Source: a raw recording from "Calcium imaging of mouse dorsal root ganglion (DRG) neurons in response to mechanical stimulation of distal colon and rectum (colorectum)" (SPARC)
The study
The authors image DRGs still connected to the colorectum ex vivo, to characterise how colorectal sensory neurons respond to mechanical and chemical stimuli and where they lie in thoracolumbar and lumbosacral ganglia.

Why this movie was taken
It is one of many recordings across mice, ganglia and stimuli. It shows the T13 DRG of a male mouse (20.7 weeks, zymosan group; the record does not explain the grouping). VGLUT2 sensory neurons express GCaMP6f, brighter when calcium rises. The file name indicates mucosal shear (fluid flow along the colorectal lining); onset times are not recorded. Only a small share of the neurons serve the colon. Top: widefield fluorescence as deposited, reduced in size. Bottom: same field, aligned, each spot's rise over baseline relative to its surroundings (black none, white 6%), lightly smoothed in space and time. It hides field-wide changes; focus shifts, movement or debris can light it up, and rings or crescents there are probably dust on the optics. 175 frames, one kept in 12 of 2100, about 35 s (timed from this mouse's other recordings); brief events can be missed. Scale not recorded.

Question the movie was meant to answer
Do any neurons in this ganglion change their calcium signal during the recording, and if so where and when?

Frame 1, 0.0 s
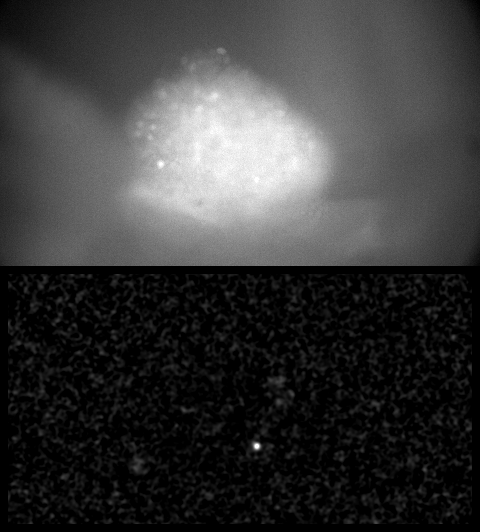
The T13 dorsal root ganglion holds the cell bodies of sensory neurons whose axons split, one branch running to the periphery (for a small minority, the colorectum) and the other into the spinal cord. Force on a colonic ending normally opens mechanosensitive channels. If the ending fires, spikes travel up the axon, and those that invade the soma open voltage-gated calcium channels, so GCaMP6f brightens within a fraction of a second and fades more slowly as calcium is pumped out or buffered. Mucosal shear should recruit very few neurons here: in the mouse splanchnic nerves, which serve the thoracolumbar ganglia, mucosal endings are only about 4% of mechanosensitive colonic afferents, and they are usually silent at rest (PMC6288476).

At the start, the ganglion is almost entirely quiet: many VGLUT2 somata show resting fluorescence, best resolved as round cells along the thinner margin, with glow from overlapping cells filling the middle. One neuron in the lower part of the ganglion already stands well above its baseline, and its compact spot matches a small bright soma in the raw image. It may be spontaneously active or already responding; without an onset time, this frame cannot decide. The brightest soma, near the opposite edge, shows no comparable rise, so its brightness probably reflects strong expression or high resting calcium. Faint, diffuse patches elsewhere are too weak to call activity.

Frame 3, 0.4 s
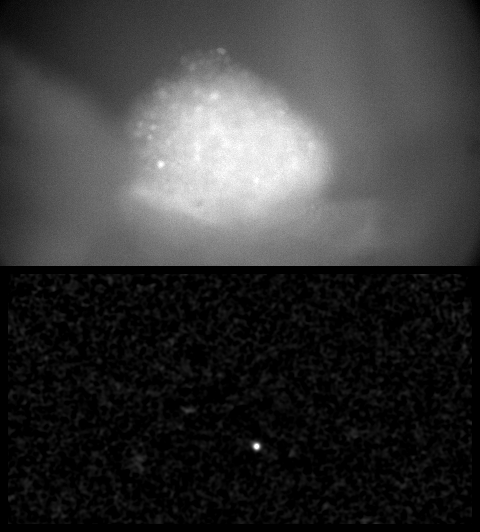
The same single neuron in the lower part of the ganglion keeps its calcium raised, and no other soma clearly joins it. Its compact GCaMP6f signal stays at the top of the display range for the whole 0.4 s, and its soma is also close to the brightest level the raw image can show, so a partial rise or fall could be hidden. A signal lasting this long fits either continued spiking or the tail of an earlier burst, since in similar recordings GCaMP6f in DRG somata usually takes 1–2 s to return to baseline (PMC6513768); the interval is too short to tell.

The broad, faint patches have weakened by 0.4 s while this cell persists. They lacked a soma's compact outline, so they were probably background fluctuation or slight tissue movement rather than firing neurons, as suspected earlier.

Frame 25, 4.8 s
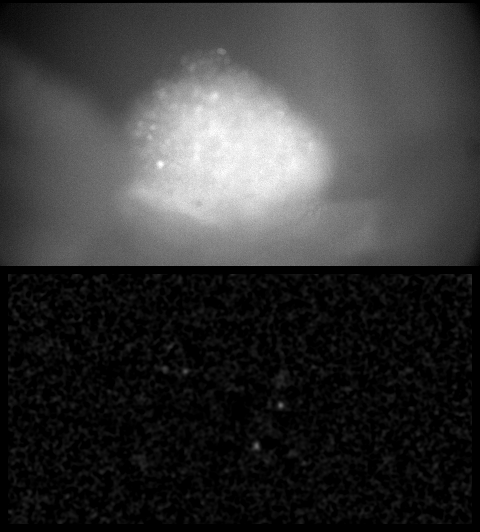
The first neuron is clearing its calcium. Its GCaMP6f signal holds at the display ceiling until about 3 s, then falls to less than half of that level by 4.8 s, and its soma merges back into the ganglion glow in the raw image. In similar recordings GCaMP6f in DRG somata takes 1–2 s to recover (PMC6513768), so after a hold of about 3 s this decline fits firing that has stopped or is tapering off.

Meanwhile a second neuron, deeper within the ganglion on the side away from the brightest soma, probably begins to respond: a compact rise appears near 3.4 s, strengthens by 4.0 s and persists at 4.8 s. It is modest, perhaps reflecting few spikes or a soma out of focus. The staggered timing suggests independent firing or different thresholds to shear; without an onset time, neither can be assigned.

Faint spots at the tapered-tip margin between 1 and 3 s, and beside the brightest soma near 3.2 s, are too brief to call. Two more toward the upper margin appear only at 4.8 s, just as the field shifts slightly, so they cannot be called active neurons.

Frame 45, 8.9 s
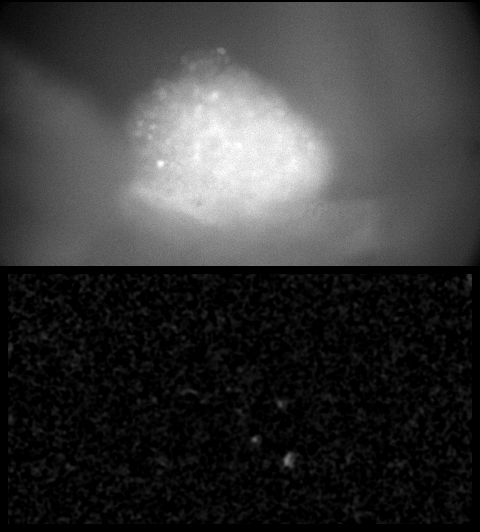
The first round of activity ends, and a few different neurons take over. The second neuron, deeper in the ganglion, holds its rise until 5.4 s, then fades to near baseline by 6.8 s as the first neuron also disappears, so both probably stopped firing and cleared their calcium. The two marginal spots are gone by 5.4 s, so they were not sustained responses.

A soma near the thin upper margin then brightens abruptly at 7.4 s, is weaker at 8.2 s and gone by 8.9 s: probably a short burst with a small calcium load, unlike the first neuron's slow decline. From 8.2 s, another rise builds near the lower edge, away from the brightest soma. It is the strongest signal now, but its lopsided shape leaves room for tissue movement.

Weaker signal also returns at the second neuron and beside the first, slightly displaced, so that may be a neighbouring cell. Such staggered, brief activity fits independent firing better than one shared drive, though without an onset time shear cannot be excluded.

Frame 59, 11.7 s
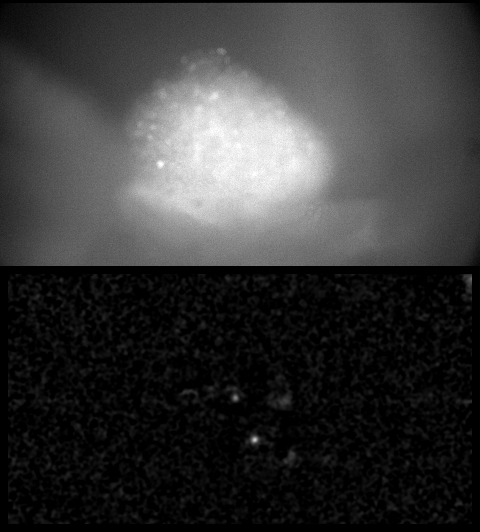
A neuron beside the first responder probably fires in two bouts. It lies about one soma's width from that cell, farther than the small field shifts could displace it, so it is a separate neuron. Its small rise at 8.9 s fades to background by 10.7 s, then GCaMP6f jumps back at 11.3 s and is brighter still at 11.7 s, now the strongest signal. A compact spot rising within about half a second fits a fresh burst of spikes invading the soma better than leftover calcium.

As that cell dims, another compact rise appears slightly deeper at 9.9 s, weakens by 11.3 s and is gone by 11.7 s: probably a different neuron with a brief, modest burst. A third spot, further inward, starts at 11.3 s and strengthens, but it lies beside dust-like arcs, so it needs to persist. The upper-margin soma that fired at 7.4 s also flickers weakly near 10.9 s.

The lower-edge signal declines without recovering, consistent with calcium clearance, though movement remains possible. The broad patch at the second neuron lacks a soma's outline, and a patch paired with a dark hollow at the lower margin, on the brightest soma's side, is probably tissue motion. Cells taking turns still suggests independent firing.

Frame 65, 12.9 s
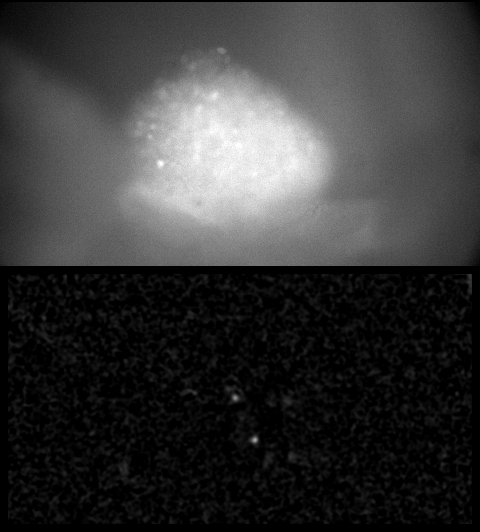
Two neurons now hold raised calcium together: the cell beside the first responder and the one further inward. The inward spot stays compact and fixed for the whole 1.2 s, looking strongest around 12.1 s, while the neighbouring arcs stay faint. It has therefore met the earlier test of persistence and is probably a soma, though one so close to dust remains less secure. The cell beside the first responder dims only slightly by 12.9 s. GCaMP6f should fade noticeably within a second after a short burst, so both cells are probably still firing at a low rate or clearing a larger calcium load slowly.

Because both rises began near 11.3 s and now overlap, the earlier picture of cells strictly taking turns is weakened. A shared drive such as shear is possible, but two cells could easily coincide by chance.

The broad patch at the second neuron fades without ever resolving into a soma, and the diffuse signal that flickers near the lower margin is probably tissue movement.

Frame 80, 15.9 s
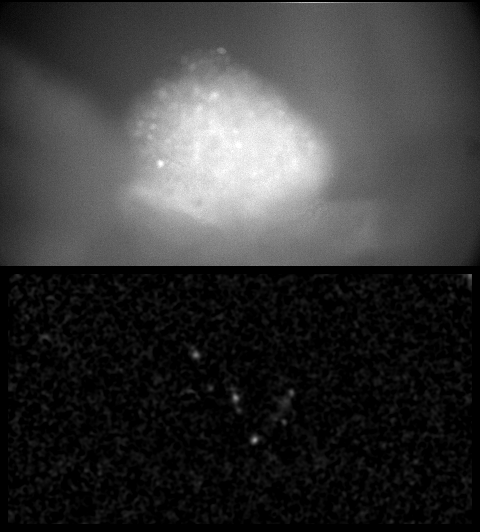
More neurons now seem to be active at once, so independent turn-taking explains the activity less well. The cell beside the first responder brightens again at 13.3 s, then settles to a lower, steady level through 15.9 s. One short burst should have faded over those 4.6 s, so it is probably still firing.

The inward cell sinks by 14.5 s and recovers by 15.9 s, suggesting a second bout. It coincides with a small bright soma in the raw image, which strengthens its identity as a neuron despite the nearby arcs. A compact rise near the upper margin starts at 15.3 s and strengthens by 15.9 s, probably a newly firing neuron.

Fainter spots beside the inward cell and around the second neuron's diffuse patch are only candidates. The field shifts slightly as they appear, though the brightest soma does not light up, which argues against movement alone. Shared drive such as shear becomes more plausible, but remains unproven without an onset time.

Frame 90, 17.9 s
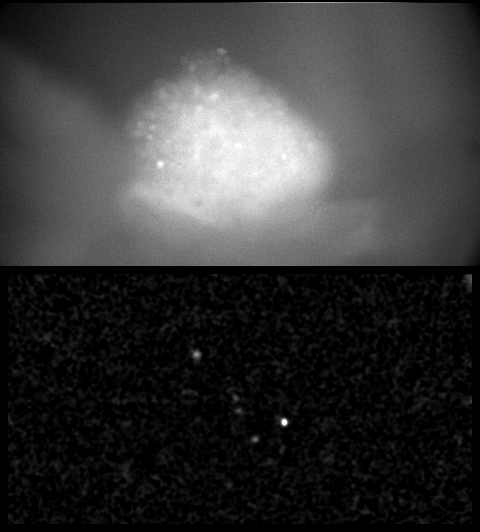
A neuron beside the second neuron's diffuse patch, only a faint candidate earlier, now shows one of the strongest responses so far. Its GCaMP6f signal climbs from 15.9 s to the display ceiling by 16.9 s and stays there through 17.9 s, and a small soma now stands out from the ganglion glow at the same place. This confirms it as an active cell. A climb over about a second suggests calcium summing across repeated spikes, though the temporal smoothing stretches it somewhat.

Other cells take different courses. The upper-margin neuron holds its rise for most of the interval and dims only slightly at the end, so it is probably still firing. The inward cell reaches a second peak near 16.4 s, then fades like the one beside the first responder, consistent with slowing discharge and calcium clearance. The diffuse patch disappears and is not established as a neuron. The spot beside it, toward the tapered tip, brightens to a compact peak at 16.1–16.5 s and is gone by 16.9 s; that is probably a short burst in a separate neuron.

One cell surges while its neighbours decline, which weakens a single synchronous drive, but endings with different thresholds or adaptation could still share shear.

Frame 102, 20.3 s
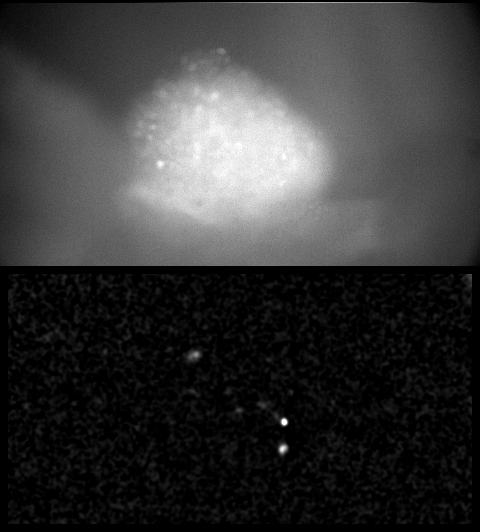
A new neuron joins the surging cell. Its GCaMP6f signal emerges at 18.3 s on the side toward the lower margin, climbs stepwise and nears the display ceiling by 20.3 s, when a small bright soma stands out there in the raw image. A rise over about two seconds is far slower than a single spike's, so calcium is probably building up across repeated spikes. The surging cell stays at the ceiling, now for over three seconds, which implies continued firing or a large, slowly cleared load.

The cell beside the first responder fades into background by about 19.5 s, so its long bout has probably ended, while the inward cell stays weak. The neuron nearer the tapered tip brightens again for well under a second around 18.7 s, so it probably fires intermittently. The upper-margin neuron dims until about 19.5 s, then its signal recovers and spreads sideways, suggesting renewed firing with an adjoining cell, although slight movement could stretch it.

A faint streak reaching the surging soma at 20.3 s might be its axon, but is too brief to trust. Neighbouring cells rising a second or two apart fit staggered recruitment by shear or coincidence.

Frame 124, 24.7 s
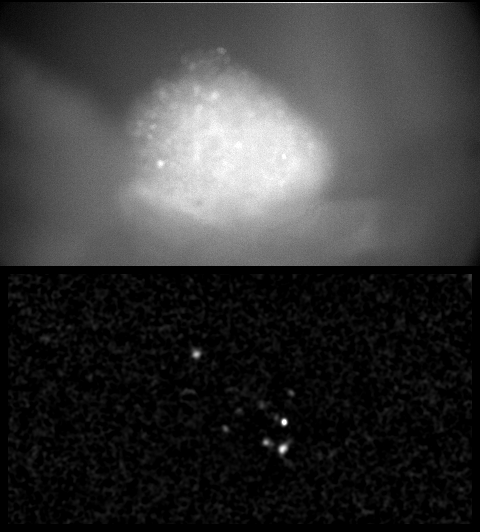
Several neurons now sustain their calcium together instead of taking turns. The surging cell has stayed at the display ceiling for nearly eight seconds, and its neighbour toward the lower margin also remains strongly raised. GCaMP6f should fall visibly within seconds of a single burst, so both are probably still firing, although slow clearance of a large load could prolong the signal.

Activity also appears in more cells. A spot just inward of that neighbour emerges at 22.5 s, weakens at 23.3 s, then is clearest at 24.7 s, suggesting renewed firing. A fainter spot deeper inside the ganglion strengthens from 23.3 s and is probably another soma. The neuron nearer the tapered tip returns from 23.7 s, peaks at 24.1–24.5 s and fades, another short bout at the same place.

The upper-margin neuron persists as one compact spot, so its earlier sideways spread does not establish a second cell. The supposed axon streak breaks into weak, separate spots, so an axon is unlikely. Overlapping plateaus favour prolonged drive, possibly shear, but ongoing spontaneous discharge would look similar.

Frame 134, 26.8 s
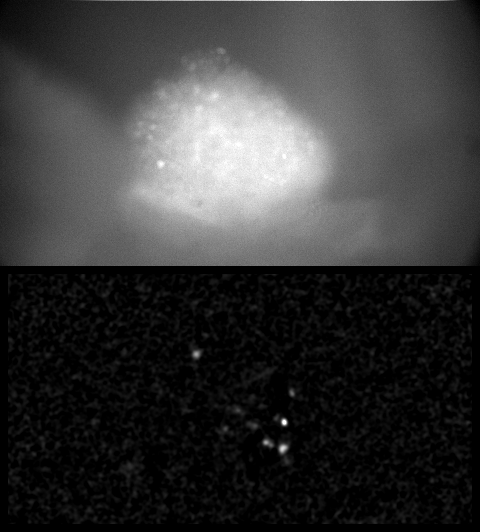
Sustained firing probably continues in the main group of neurons. The upper-margin neuron barely changes and the surging cell's neighbour toward the lower margin stays strongly raised. Calcium entry must roughly balance removal to hold such levels, so continued spiking explains these two better than slow clearance alone. The surging cell is still at the display ceiling after about ten seconds, but it is saturated in the raw image too, so its true course is hidden.

Weaker cells fluctuate around them. The neuron nearer the tapered tip disappears by 25.1 s, returns at 25.7 s and is clearest at 26.1–26.4 s, again firing intermittently. The spot inward of the lower-margin neighbour dips and recovers, while one touching the surging cell brightens briefly around 25.7 s, perhaps from another soma. The deeper spot persists until 26.4 s, then weakens.

Faint patches and a streak at 26.8 s accompany a field shift, so they do not establish new cells. Steady and intermittent firing side by side could reflect different adaptation to shear, or spontaneous activity.

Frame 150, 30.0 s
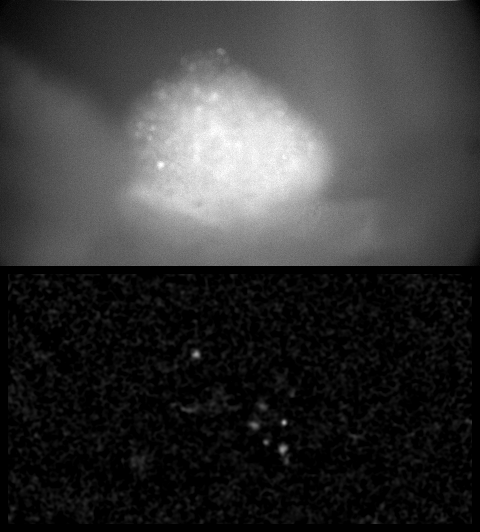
The surging cell finally begins to clear its calcium, after about twelve seconds at the display ceiling. Its GCaMP6f signal comes off the ceiling around 29.0 s and is clearly dimmer by 30.0 s, when its soma also stands out less in the raw image. Its firing is probably slowing, through adaptation of its ending or a weakening drive. Focus loss alone is less likely, because the upper-margin neuron stays nearly steady.

Decline is not uniform. The lower-margin neighbour remains raised but slightly dimmer, the spot inward of it flickers and ends weak, the tapered-tip cell fades, and the earlier deep spot disappears by about 29.4 s. Meanwhile a different neuron, between that deep spot and the surging cell, brightens from about 26.8 s, is strong by 27.4 s and persists. Its onset coincides with the field shift, but its compact signal outlasts it, so it is probably a newly firing soma. The lower-edge signal also returns weakly near 27.4 and 29.8 s, at the place where it rose at 8.9 s. This mixture suggests cell-by-cell changes in firing rather than one abrupt end to shear.

A wavy line across the middle grows after the same shift, along arcs that were visible from the start. It is therefore probably dust on the optics, not an axon, and the faint spot at its end, stronger from 29.4 s, stays only a candidate.

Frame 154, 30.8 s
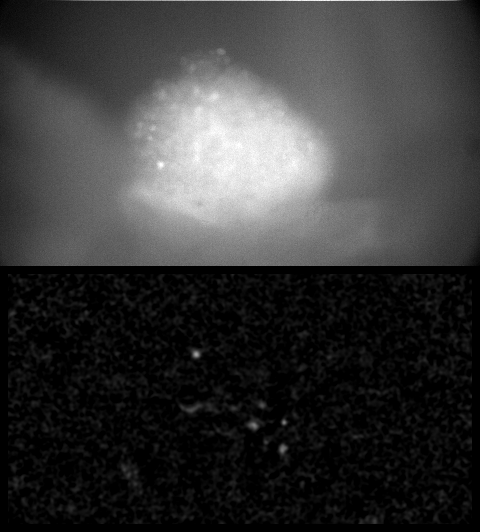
The surging cell keeps clearing its calcium, now about two seconds into its decline. Its GCaMP6f signal shrinks and dims steadily from 30.0 to 30.8 s, and its soma is hard to pick out from the ganglion glow. The spot inward of the lower-margin neighbour also drops, from a clear spot to almost background, so its intermittent firing has probably paused. The lower-margin neighbour itself dims only slightly.

The group still does not switch off together: the upper-margin neuron holds nearly steady, and the neuron that began near 26.8 s stays raised or strengthens slightly. Continued discharge in these cells alongside slowing in others fits different adaptation, or independent firing, better than one sudden end to shear. However, the raw image softens a little, so a focus change could exaggerate the dimming of some cells and favour others at different depths. The wavy line persists without reaching an active soma, as dust would, and the faint spot at its end also persists but remains only a candidate.

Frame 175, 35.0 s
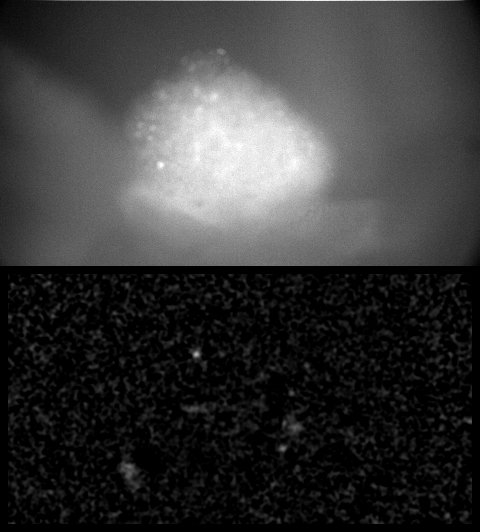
The sustained activity breaks up cell by cell as the recording ends. The surging cell falls to about a fifth of its ceiling by 32.2 s and stays weak, so its main discharge has probably ended. The neuron that began near 26.8 s stays raised until then, fades over about two seconds and is nearly gone by 35.0 s. The lower-margin neighbour dims, partly recovers at 33.6 s and ends weaker, while the upper-margin neuron remains raised after almost 20 s, probably through tonic discharge.

A neuron close to the brightest soma, which had shown only faint flickers near 3.2 and 9.7 s, probably fires two short bursts: its compact GCaMP6f rise appears by about 31.4 s, peaks at 32.6 s, dips, peaks again at 33.6 s and is nearly gone by 35.0 s, with a small soma standing out there in the raw image. Recruitment while others decline argues against one common switch-off.

A new broad patch grows just beyond the surging cell from about 32.2 s, perhaps from a deep, out-of-focus neuron, but movement remains possible. The patch paired with a dark hollow at the lower margin is probably tissue motion.

Several neurons clearly changed their calcium, but without a stimulus time, shear responses cannot be separated from spontaneous firing.

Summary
The T13 ganglion holds sensory somata that report their axons' firing: spikes invading a soma open calcium channels, GCaMP6f brightens, and pumps and buffers then clear the calcium. Most VGLUT2 neurons showed no detectable change.

One neuron in the lower part of the ganglion was already raised at 0 s, held until about 3 s and cleared by about 5–7 s. Brief, modest rises followed in different cells until about 11 s, some indistinguishable from tissue movement. From 11.3 s, rises overlapped and lasted longer: usually one or two clear cells at a time before 15 s, and three to six afterwards. An upper-margin neuron rose at 15.3 s and stayed raised, with a dip near 19.5 s, to the end. A surging cell toward the tapered tip reached the display ceiling by 16.9 s and held it until about 29 s; its lower-margin neighbour joined from 18.3 s. A neuron nearer the tip fired in short bouts (near 16.3, 18.7, 24.3 and 26.4 s), so sustained and intermittent firing probably ran side by side. A further neuron was recruited from about 26.8 s, and another, beside the brightest soma, from about 31.4 s, while the surging cell fell to about a fifth of its ceiling by 32.2 s.

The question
Yes: several neurons changed their calcium signal, so the movie answers whether, where and when clearly for the strongest cells and partly for the rest. The best evidence is the first neuron (0 to about 5 s), the surging cell (15.9–32.2 s), its lower-margin neighbour (18.3 s onward) and the upper-margin neuron (15.3 s onward). Each is compact and fixed in place, and the first three match small somata in the raw image. Fainter spots are probable neurons at best, the broad patches may be movement, and the wavy line after 26.8 s is probably dust on the optics. The movie cannot show whether shear caused any change, because no onset time is known, nor whether these cells serve the colon. Two other recordings of this ganglion, one with shear and one probably with distension, also show staggered rises starting within the first seconds. The upper-margin soma that fired briefly at 7.4 s is active in both, and the tapered-tip neuron probably is too. The pattern is therefore not specific to this shear run.

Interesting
1. The surging cell stayed at the display ceiling for about 12 s, while others rose for only a second or two. Mucosal endings reportedly give brief bursts and are rare in the splanchnic pathway (PMC6288476), so a prolonged response does not look like a typical mucosal afferent; another afferent class, ongoing discharge or slow calcium clearance are alternatives. The difference in duration is clear, but the surging cell is saturated, so its true time course and its cause are uncertain. Repeated, timed shear with recordings from single axons would test it.

2. Most later activity gathered in the half of the ganglion toward the tapered tip, with neighbours active together. This could mean grouped projections, or coupling through satellite glia, which rises around colonic neurons after colonic inflammation in mice (PMC4602093). Confidence is low, since depth and focus bias which cells are seen, and neighbours rose seconds apart. Colonic retrograde tracing, optical sectioning and gap-junction blockers would help.

3. One neuron was active at the first frame, recruitment stayed staggered, and at least one cell fired again under a different stimulus. Ongoing discharge, perhaps from sensitised endings or injured axons, explains this more simply than shear, although a neuron sensitive to several stimuli is possible. Confidence is moderate that firing was not synchronous, but low on its origin. Baseline recordings without flow, then silencing the colonic nerve, in zymosan and control mice, would separate these.

